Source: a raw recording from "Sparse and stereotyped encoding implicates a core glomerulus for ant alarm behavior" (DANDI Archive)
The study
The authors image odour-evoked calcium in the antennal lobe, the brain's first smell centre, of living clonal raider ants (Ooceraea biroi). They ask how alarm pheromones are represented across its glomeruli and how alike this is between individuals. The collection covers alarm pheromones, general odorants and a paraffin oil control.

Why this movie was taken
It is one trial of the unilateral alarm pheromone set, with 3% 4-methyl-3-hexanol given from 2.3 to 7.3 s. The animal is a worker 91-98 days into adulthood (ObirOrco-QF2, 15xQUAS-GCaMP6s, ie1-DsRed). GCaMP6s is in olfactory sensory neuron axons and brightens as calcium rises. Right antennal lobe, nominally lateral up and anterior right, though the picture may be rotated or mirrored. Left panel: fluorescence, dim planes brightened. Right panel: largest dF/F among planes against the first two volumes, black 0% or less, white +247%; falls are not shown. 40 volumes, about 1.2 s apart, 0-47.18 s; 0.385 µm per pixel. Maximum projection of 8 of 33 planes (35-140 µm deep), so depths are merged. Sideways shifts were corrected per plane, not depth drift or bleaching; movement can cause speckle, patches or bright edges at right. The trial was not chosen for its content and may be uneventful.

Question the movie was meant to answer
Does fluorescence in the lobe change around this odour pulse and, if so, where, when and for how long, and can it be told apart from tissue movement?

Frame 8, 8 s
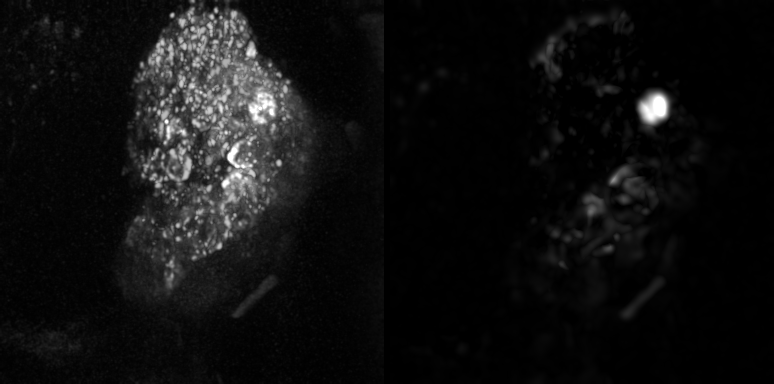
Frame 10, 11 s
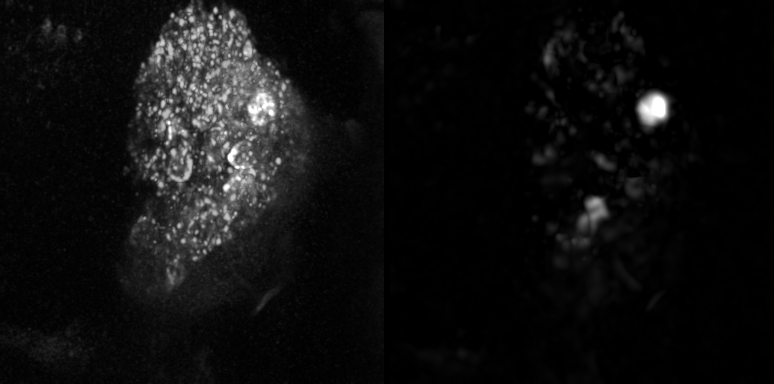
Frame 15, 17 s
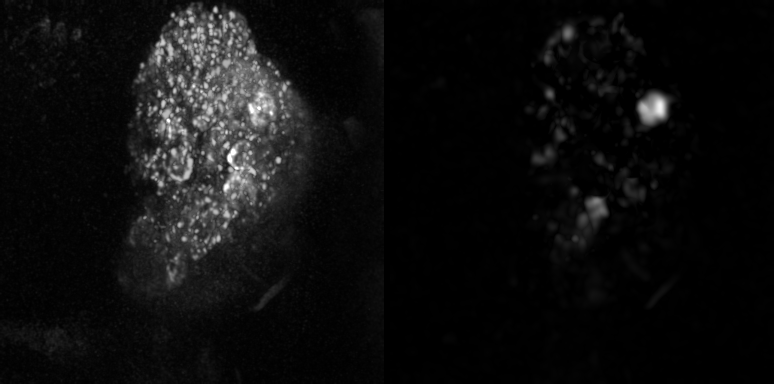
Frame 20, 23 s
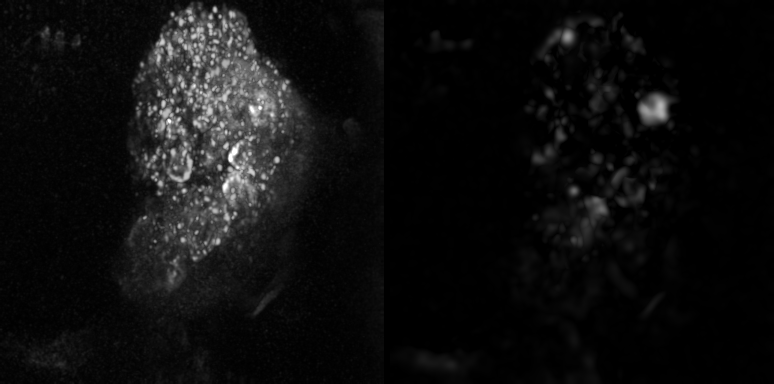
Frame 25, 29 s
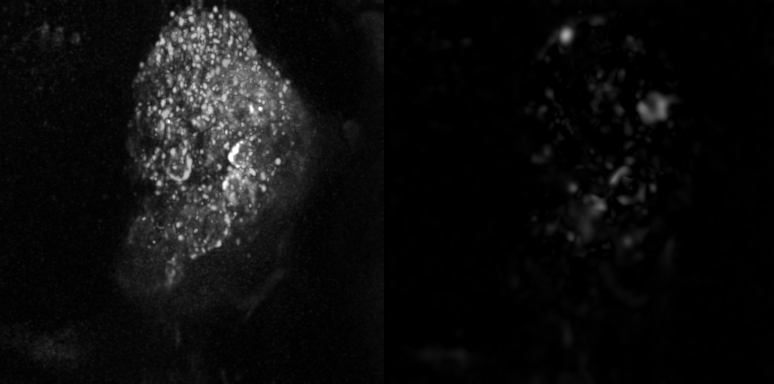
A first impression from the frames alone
The two halves rise and recover at different rates. Seen: the half nearer the lobe's edge leads about 2.5-fold at 7.3 s, keeps a saturated core longer, still leads by about a third at 17 s, and loses its lead by about 31 s. A fixed dividing notch becomes clearer as the signal falls. Inference: these could be two neighbouring glomeruli with receptors of different sensitivity, or one glomerulus with terminals that differ in release or calcium handling. If they are two glomeruli, this odour's timing code has two channels that a merged region would hide. Clipping hides the peak of the brighter half, so its true decay is uncertain.

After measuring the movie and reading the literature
Two halves differ in brightness, not recovery rate
A small patch of one ant's smell centre brightens more on one side after an alarm odour, but in both trials of that ant the two sides fade at about the same rate, and the apparent early lead of one side appears in only one of the two.

Missing first: single planes, a synapse stain and a concentration series are not available, so whether this patch is one glomerulus or two is untested. The data used are two trials of one ant.

An alarm odour makes a patch about 11 µm across brighten near the lobe's edge. The first reader saw two halves that rise and recover at different rates. The picture is described fairly: at 7.3 s the edge-side core reads 146% and the inner core 67%, the lead later falls to 1.1-1.5-fold, and it has gone by about 37 s. A notch between the cores appears in 2 of 2 trials.

Different amplitude is not different rate. In 0 of 2 trials does the dF/F ratio of the cores change significantly over the unclipped decay, and a 1.3-fold difference in decay constant would have been caught in at least 92% of runs; a 1.15-fold one could be missed. One result goes the other way: subtracting the late floor makes the inner core fade faster in the repeat, but not in this movie. The longer 'saturated core' needs only a larger signal and a display ceiling.

The early lead is weaker than it looks. Scaled to later amplitude, the edge core is ahead for one volume (0.88 against 0.51), equal to a lag of about 0.46 s. In the repeat the scaled values are 0.40 and 0.42, so the lead is in 1 of 2 trials. Raw brightening does favour the edge core at 7.3 s in both trials, and the two onset maps resemble each other, but rotated and mirrored surrogates often match as well.

Why the amplitudes differ is inferred. In this movie dF/F is high where resting fluorescence is low (r = -0.74) and the notch sits on a bright resting structure in both trials. But the correlation is only -0.21 in the repeat, where baseline division predicts a 1.83-fold difference and none is seen. It can be a partial cause only.

Projection matters. The panel takes the largest dF/F among planes read one after another, so depth merging could produce an amplitude split or notch and some of the early lead, though scan order alone would need about 13 planes for 0.46 s.

These results should not be extended to other ants: in three others, patches were less uniform and the halves could not be matched.

The source paper could not be opened. The nearest paper read, PMC11265976, treats each glomerulus as one region and names PGb and PGa; two abutting glomeruli with the same kinetics remain possible. A Xenopus study finds near-uniform presynaptic calcium within a glomerulus under constant stimulation. Nothing new is established: the claimed recovery difference is not there, and the onset hint is unreplicated.

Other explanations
All are untested as causes. 1) Scan timing and depth merging: planes are read in sequence over 1.2 s and merged. The early lead equals about 0.46 s, or about 13 planes (63 µm) by scan time alone, too deep for an 11-µm patch; a partial contribution only. About 10% as main cause of the lead. 2) Two abutting glomeruli, such as the published PGa and PGb: about 15%. For: two cores and a repeatable notch (2 of 2 trials), uneven resting brightness fails to predict the repeat, and the floor-subtracted repeat shows some difference. Against: joint size about 11 µm, one ring-like outline, matched dF/F decay. Two glomeruli may share kinetics, so matched decay does not exclude them. The ketone site in the same ant lies about 30 px (11 µm) away, but registration was poor (NCC 0.40). 3) One glomerulus with terminals of different onset: about 7%. For: scaled lead at one frame in 1 of 2 trials, raw-panel right lead in 2 of 2, onset maps correlating at 0.48-0.64. Against: no scaled dF/F lead in the repeat; rotated or mirrored surrogates reach as high in 38% and 12% of cases. 4) Sideways movement: centroid moves about 2 px in this movie and about 3 px in the repeat over frames 8-28, unlikely as main cause; depth drift is not corrected, and speckle rises late.

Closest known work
Nearest opened: PMC11265976. Same: lab, species, indicator line, imaging volume; names PGb and PGa, PGa not responding to 4-methyl-3-heptanone. Differs: whole-glomerulus measures and other ages and odours. PMC8270923 (opened in passages): in Xenopus glomeruli presynaptic calcium is homogeneous under constant stimulation, with small sensitivity differences between regions when concentration varies. Same question; different animal and method. PMC6265328 (search abstract only, not opened): functionally mixed glomeruli rare in OMP heterozygous mice, frequent in knockouts. PMC13733831 (opened, abstract only): spontaneous activity in ant pupae, not odour responses. Left as new: nothing established; only an unreplicated onset hint.

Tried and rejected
Baseline division as the full cause: demoted, since it predicts 1.83 in the repeat where 1.00 is seen. Raw left panel as a decay test: rejected, because it clips, equalises planes and contains drifting bright structures. Its answers conflict: in all pixels of this movie the right fades faster (raw ratio about 0.9 falling to 0.25-0.6), in never-clipped pixels the left does (0.059 of 0.200 left, 0.125 of 0.228 right), and in the repeat the left goes negative. The 99.1% first component as proof of one decay: weak, since the components were not mean-centred. The 0.64 and 0.72 map correlations as proof of a fixed gradient: rejected after surrogates. Ketone registration: inconclusive.

